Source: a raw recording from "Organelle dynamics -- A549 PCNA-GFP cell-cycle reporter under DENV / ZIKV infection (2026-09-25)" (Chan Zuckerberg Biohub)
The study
Live A549 human lung adenocarcinoma cells, endogenously tagged with PCNA-GFP, were left uninfected or infected with dengue or Zika virus at MOI 5 (70,000 cells seeded per well) and imaged in 3D on the mantis label-free and light-sheet microscope. The collection records cell and organelle dynamics during infection; with this marker, 33 fields were filmed per condition.

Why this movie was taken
It is one of the dengue fields, not selected for its content, so it may be uneventful. Left: PCNA-GFP in white, a cell-cycle reporter that marks DNA replication foci in S phase. Right: label-free phase of the same field, one plane. No channel reports which cells are infected. 91 frames, 30 min apart, 3 to 48 h after infection, so infection precedes the first frame; 0.227 µm per pixel. Fluorescence is a projection that may not span the cells' whole depth, reduced in size and shown at fixed contrast with gamma 0.55; the brightest parts can saturate. Bleaching, drift and focus are uncorrected. Fields of one well can overlap, so they are not independent replicates.

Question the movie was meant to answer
How, if at all, do the PCNA signal, cell-cycle progression and the cells' appearance in phase change over time in a culture exposed to dengue virus?

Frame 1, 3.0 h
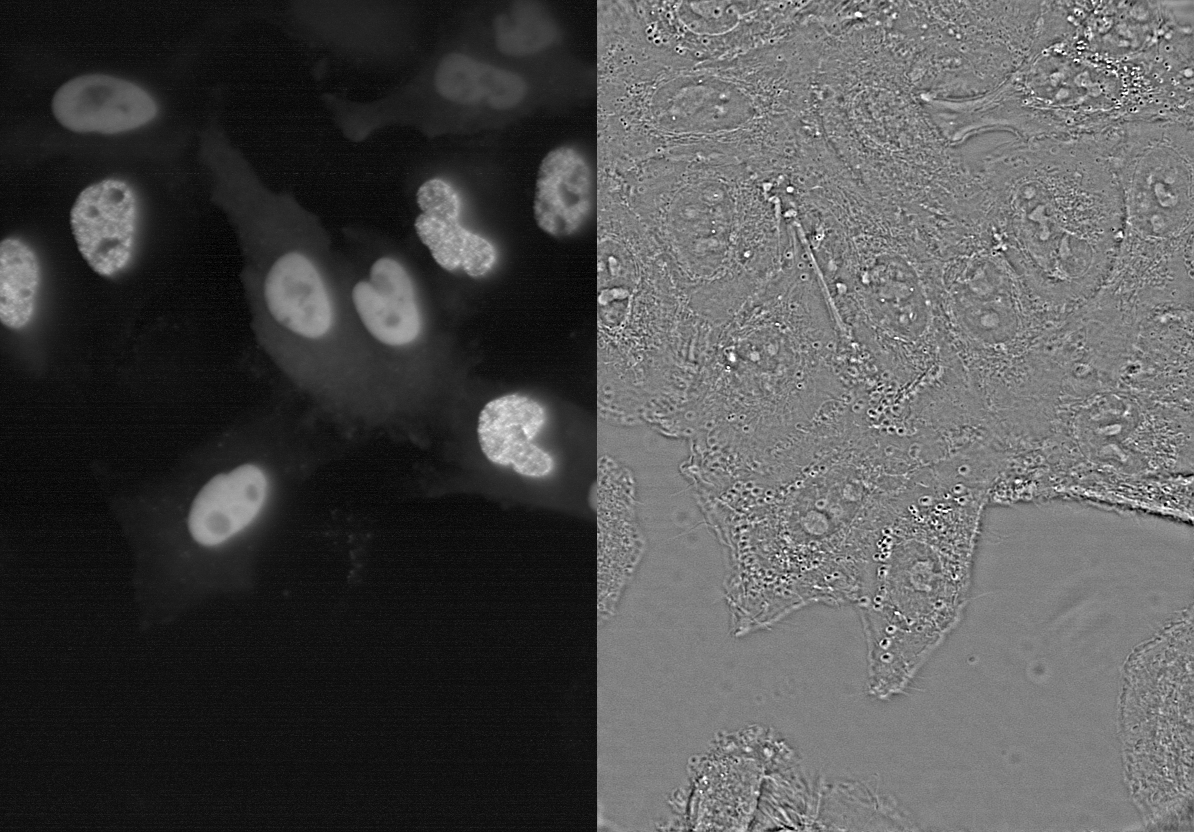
These A549 lung epithelial cells carry tagged PCNA, the sliding clamp that tethers DNA polymerases to their template. In G1 and G2 PCNA is mostly diffuse in the nucleus; in S phase it gathers at replication sites, typically as many fine foci early and fewer, larger clumps late. Dengue is an RNA virus that copies itself on remodelled ER membranes, so it does not need host DNA replication, but it could alter cycling indirectly through stress, interferon signalling or death.

At 3 h the culture is cycling asynchronously. About five nuclei, including two deeply lobed ones, have densely speckled PCNA, so they are replicating DNA, probably in early to mid S. The others have smooth PCNA excluded from nucleoli, and one frame cannot separate G1 from G2. The paired smooth nuclei in the centre could be recent sisters or share one cell. A droplet-rich cell at the free margin has a clear nucleus in phase but almost no PCNA signal, perhaps from low expression, quiescence or loss of the tag.

The cells are flat and well attached, with distinct nucleoli and no mitotic rounding or obvious death. Dengue would probably still be entering or starting translation, so this is a near-baseline state, and it does not show which cells are infected.

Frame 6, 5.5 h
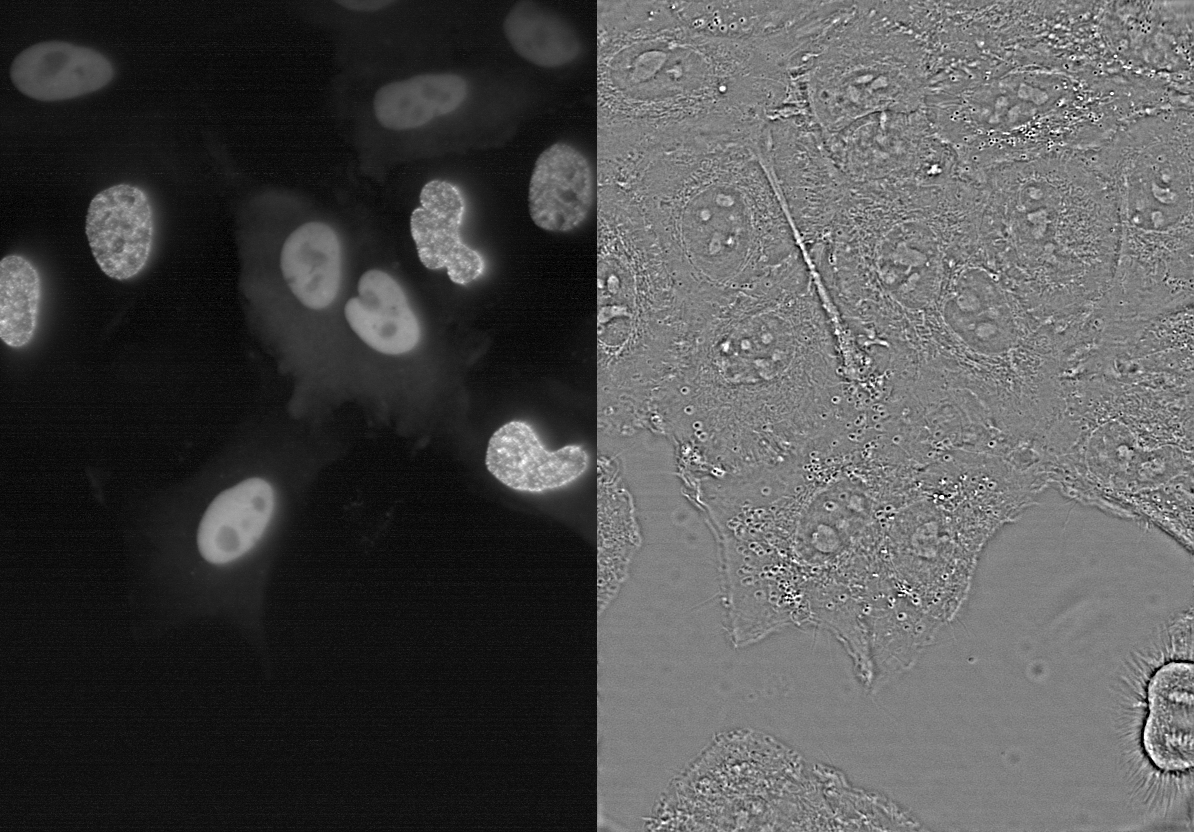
The culture keeps cycling, and mitosis is completing in cells that the reporter barely marks. A neighbour near the upper margin rounded up by 3.5 h and was two flat cells by 4.0 h; their nuclei and nucleoli are now clear in phase, with little or no PCNA signal. At the free edge another cell has rounded on retraction fibres. Its two internal bands suggest separating chromosomes in anaphase, again without evident signal. Dark nuclei therefore need not mean quiescence: low expression or absence of the tag now better explains the droplet-rich cell too.

The speckled nuclei remain in S phase. In the two lobed ones, foci become more distinct along the nuclear rim, perhaps a shift toward mid-S replication of peripheral chromatin. Smooth nuclei stay smooth, so none visibly enters S. The central pair stays together while its long process withdraws, as in ordinary migration.

No death or obvious dengue-related change is visible; infection has not stopped division across this culture.

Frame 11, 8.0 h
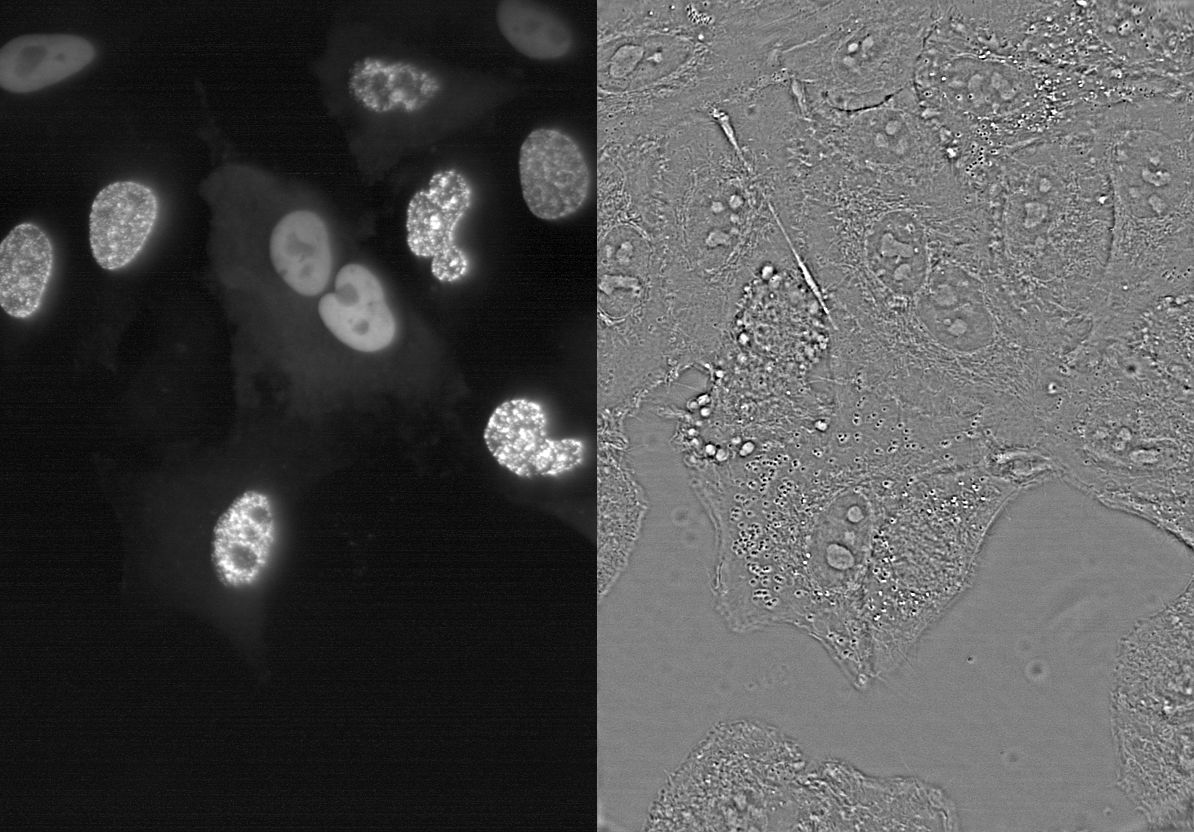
Two cells whose PCNA had stayed smooth through 7.0 h load it abruptly into foci: the one at the free margin at 7.5 h, the one near the upper edge at 8.0 h, after only a faint mottling at 7.5 h. Entry into S phase would do this, but early foci are usually fine and these nuclei also shrink slightly, so DNA damage or stress driving PCNA onto chromatin is possible. In the marginal cell, clear nucleoli argue against late prophase. The lobed nuclei now carry fewer, larger clumps, consistent with progress toward late S; the central pair stays smooth.

A PCNA-dark cell beside the pair's process rounds onto retraction fibres by 7.5 h, then becomes a granular, blebbed heap with no visible nuclei. Rounding on fibres suits mitosis with a blebbing exit, though death is not excluded. The nucleus of the droplet-rich dark cell also fades from phase, as happens when nucleoli dissolve in prophase, but early distress could look similar. The cell in apparent anaphase had flattened by 6.0 h, supporting completed division. Nothing here points to dengue.

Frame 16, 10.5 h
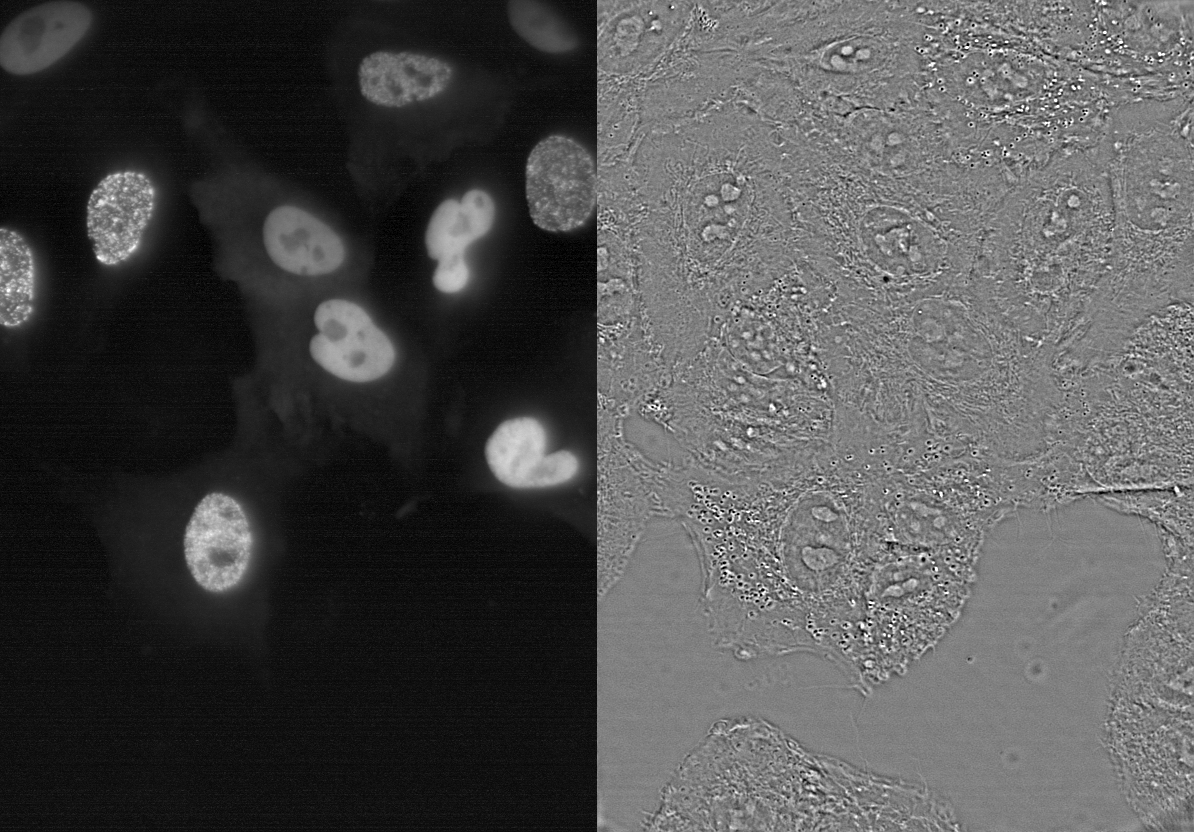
The two lobed nuclei finish S phase. Their PCNA thins to sparse, bright late-replication foci by 9.0 h and is almost entirely diffuse by 9.5 h, as clamps unload and the nuclei enter G2. Foci were already present at 3 h, so S phase lasted at least about 6 h, and the lobes of each nucleus finish nearly together.

In the marginal and upper nuclei, the coarse foci relax into finer speckle as both nuclei enlarge. This favours early S phase, though recovery from brief stress is not excluded. The two nuclei opposite the lobed pair develop brighter clumps, probably advancing through S. The central pair stays smooth as its nuclei move apart.

The droplet-rich dark cell divides: the fading of its nucleus was prophase, followed by rounding at 8.5 h and two daughters at 9.0 h, whose nuclei are clear by 10.5 h. The granular heap also flattens and regains nuclear outlines, favouring mitotic exit over death. Replication and division therefore continue, with no clear dengue effect.

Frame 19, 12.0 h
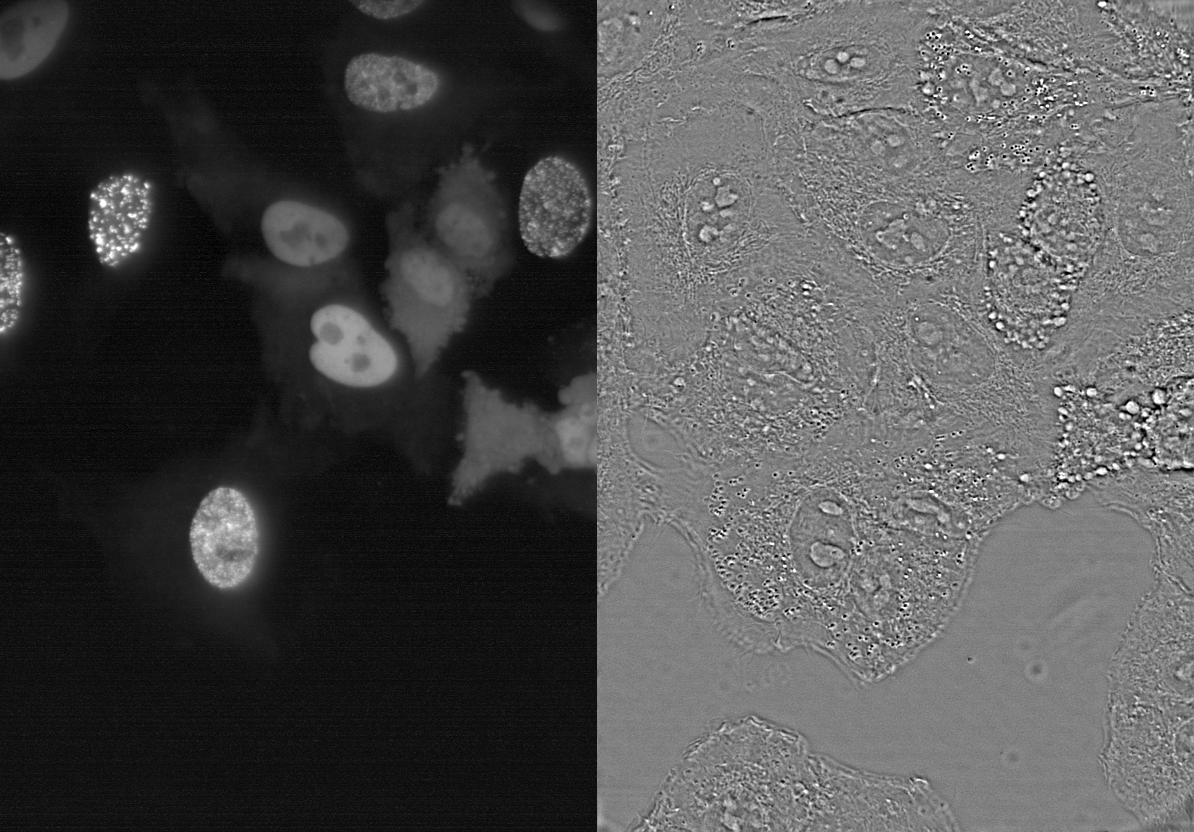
The two lobed cells carry their replicated DNA through mitosis almost in step. At 11.0 h both have rounded and PCNA fills each cell, because the nuclear envelope has broken down. The lower cell shows a central PCNA-poor band matching a plate in phase, so it is probably in metaphase, with condensed chromosomes excluding the clamp. By 11.5 h the upper cell has split into two blebbing daughters, and by 12.0 h each reimports PCNA into a single oval nucleus, so the lobed shape has not visibly carried over. The lower cell pinches into a blebbing compartment with no visible nucleus, still joined to a part at the field edge where PCNA is returning to a nucleus, so its cytokinesis may be uneven. Most PCNA is still cytoplasmic, as expected just after exit.

Foci had nearly gone by 9.5 h, so G2 lasted only about 1.5–2 h, arguing against a G2 arrest in these cells. The blebbing supports reading the earlier granular heap as mitotic exit.

The two nuclei opposite gather PCNA into fewer, brighter clumps, approaching late S, while the right-edge nucleus sharpens its foci. The marginal nucleus stays speckled and the central pair smooth. No dengue effect is evident.

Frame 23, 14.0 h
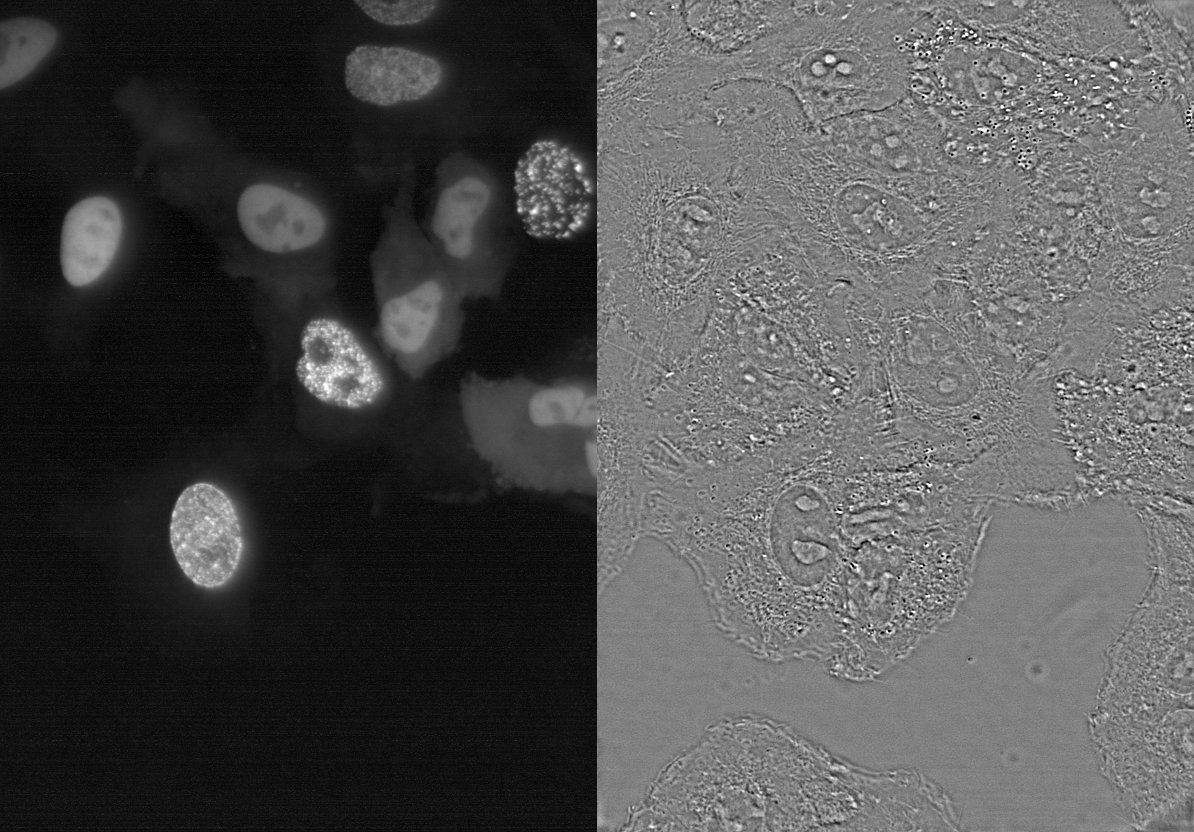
A new S phase starts in the central pair. The lower nucleus, smooth for at least 10 h and so probably in G1, shows faint speckle at 13.0 h, and by 13.5 h PCNA is concentrated in many bright foci as the nucleus contracts slightly. This repeats the abrupt onset at 7.5–8.0 h in the marginal and upper nuclei, which still have persistent fine foci. That strengthens S entry over transient damage, though stress loading is not excluded. Its partner stays smooth, so the two are not in step.

Opposite, the heavily clumped nucleus becomes almost wholly diffuse within 30 min, with only tiny foci at 12.5 h, as the last clamps unload and it enters G2. The right-edge nucleus gathers fewer, larger foci, moving toward late S.

The upper mitotic daughters spread and concentrate PCNA in their nuclei. The lower blebbing compartment never gains a nucleus of its own; by 14.0 h its blebs are gone and it is continuous with the cytoplasm around a notched nucleus, so cytokinesis has probably failed there. Dengue exposure has not blocked S entry or completion here.

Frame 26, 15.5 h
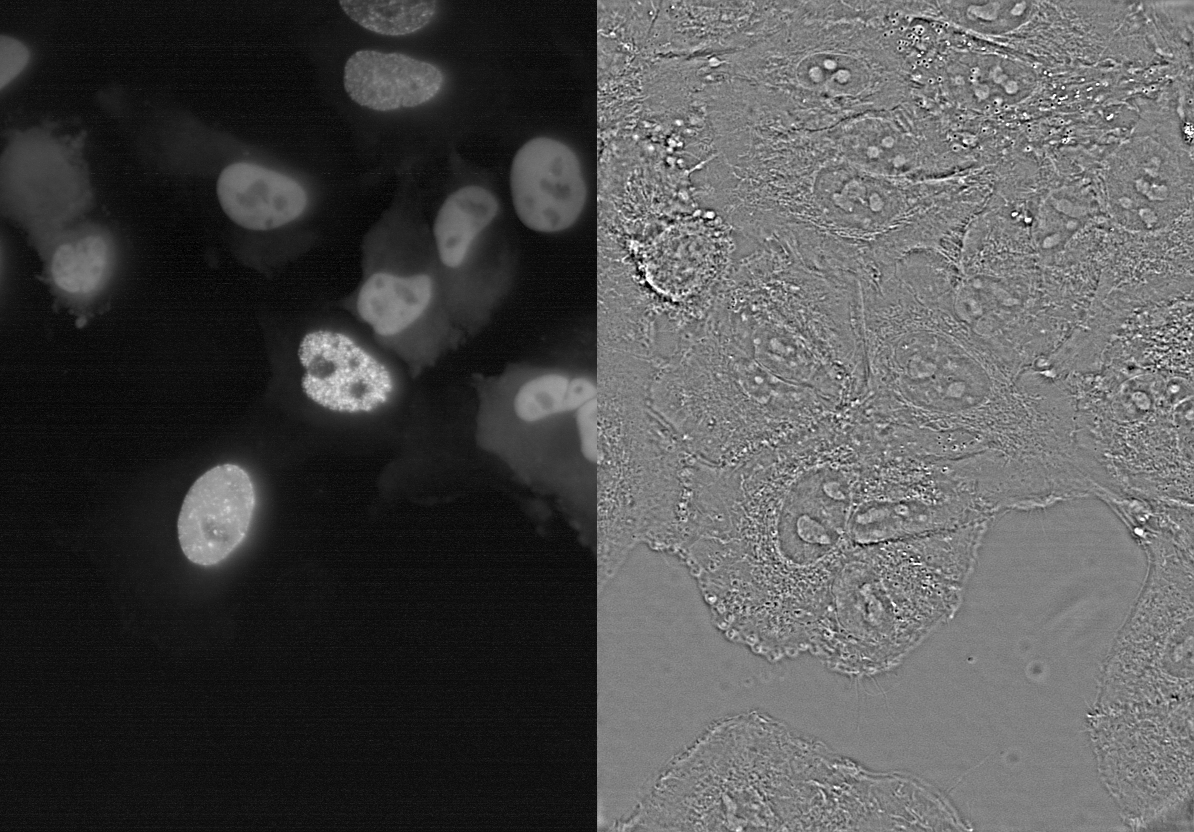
Three cells show their clamps leaving chromatin or their nucleus. The smooth left nucleus, which entered G2 near 12.5 h, loses its nucleolar shadows at 14.5 h, as expected in prophase. By 15.0 h PCNA fills a pinched, blebbing cell in late anaphase or cytokinesis, and by 15.5 h the lower compartment has reimported PCNA into a mottled nuclear area. The upper compartment shows no distinct nucleus. G2 was again only about 2 h.

The right-edge nucleus still holds bright, coarse late-S foci at 14.5 h but is diffuse at 15.0 h, with nucleoli clear: its clamps have unloaded and it has probably entered G2. The marginal nucleus loses about half of its focal contrast at 15.0 h too, keeping a few foci inside and along its rim. Its focal phase began at 7.5 h, so after 7.5 h it may be nearing the end of S phase, but the remaining foci mean that a pause in replication, or repair, is also possible.

The lower central nucleus stays densely speckled, its partner smooth. Dengue exposure still produces no visible arrest here.

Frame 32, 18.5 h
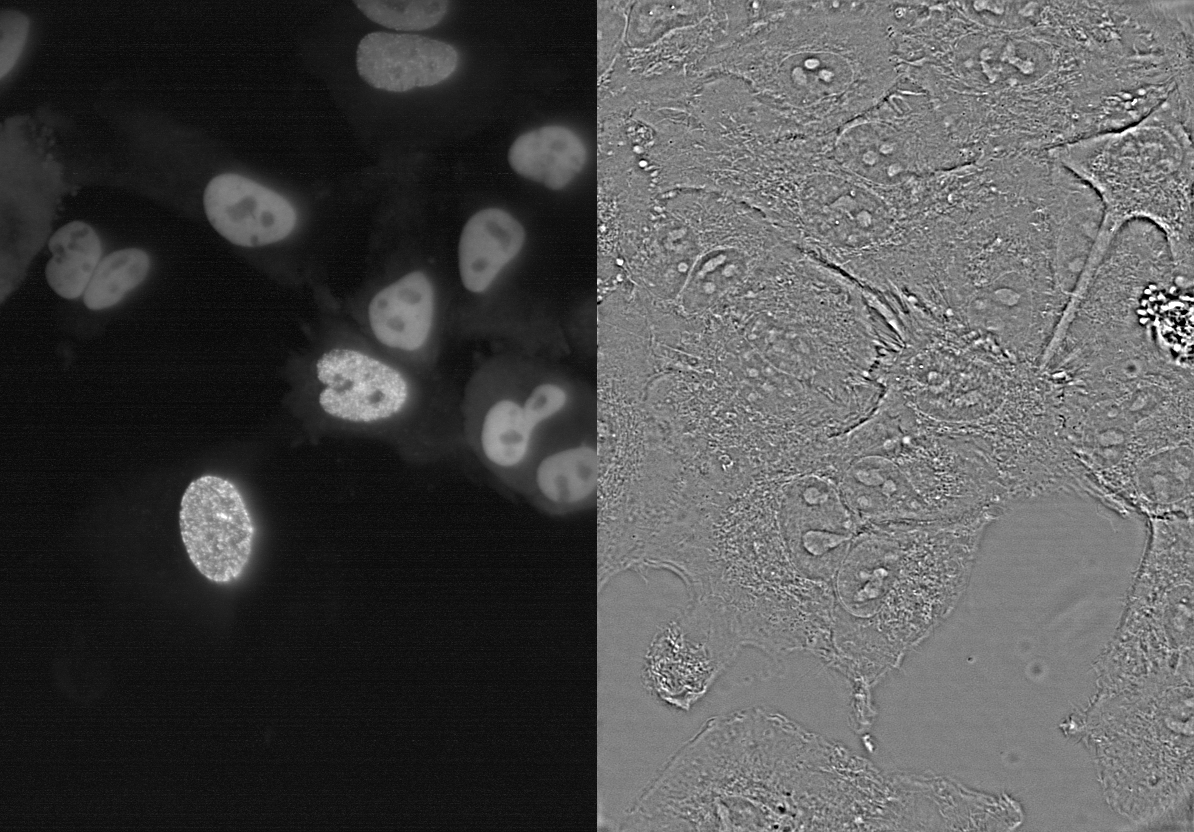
The marginal nucleus is still replicating: its foci multiply from about 17.0 h and crowd the interior and rim by 18.5 h, resembling mid-S, so the dimming at 15 h was only a pause. Eleven hours after foci first appeared, either its S phase is long or the earlier foci included stress or repair loading. The lower central nucleus also stays speckled, while a nucleus at the upper margin, densely focal until 17.5 h, turns mostly diffuse at 18.0 h, probably leaving S.

The left division yields two adjacent nuclei, distinct by 16.0 h, both beside the lower compartment, while the upper compartment flattens without a visible nucleus; incomplete cytokinesis is possible. One nucleus in the cell opposite has two joined lobes, so nuclear lobing can occur after mitosis.

At 18.5 h the right-edge cell suddenly retracts onto a taut process and its nucleus becomes smaller and mottled, perhaps preparing for mitosis about 3.5 h after foci vanished. The lower central cell and free margin contract too. At the field edge a cell with barely detectable PCNA retracts on fibres at 16.5 h and is a refractile, blebbed mass from 17.5 h, with no daughters by 18.5 h, so it is probably dying. Dengue's role is unresolved.

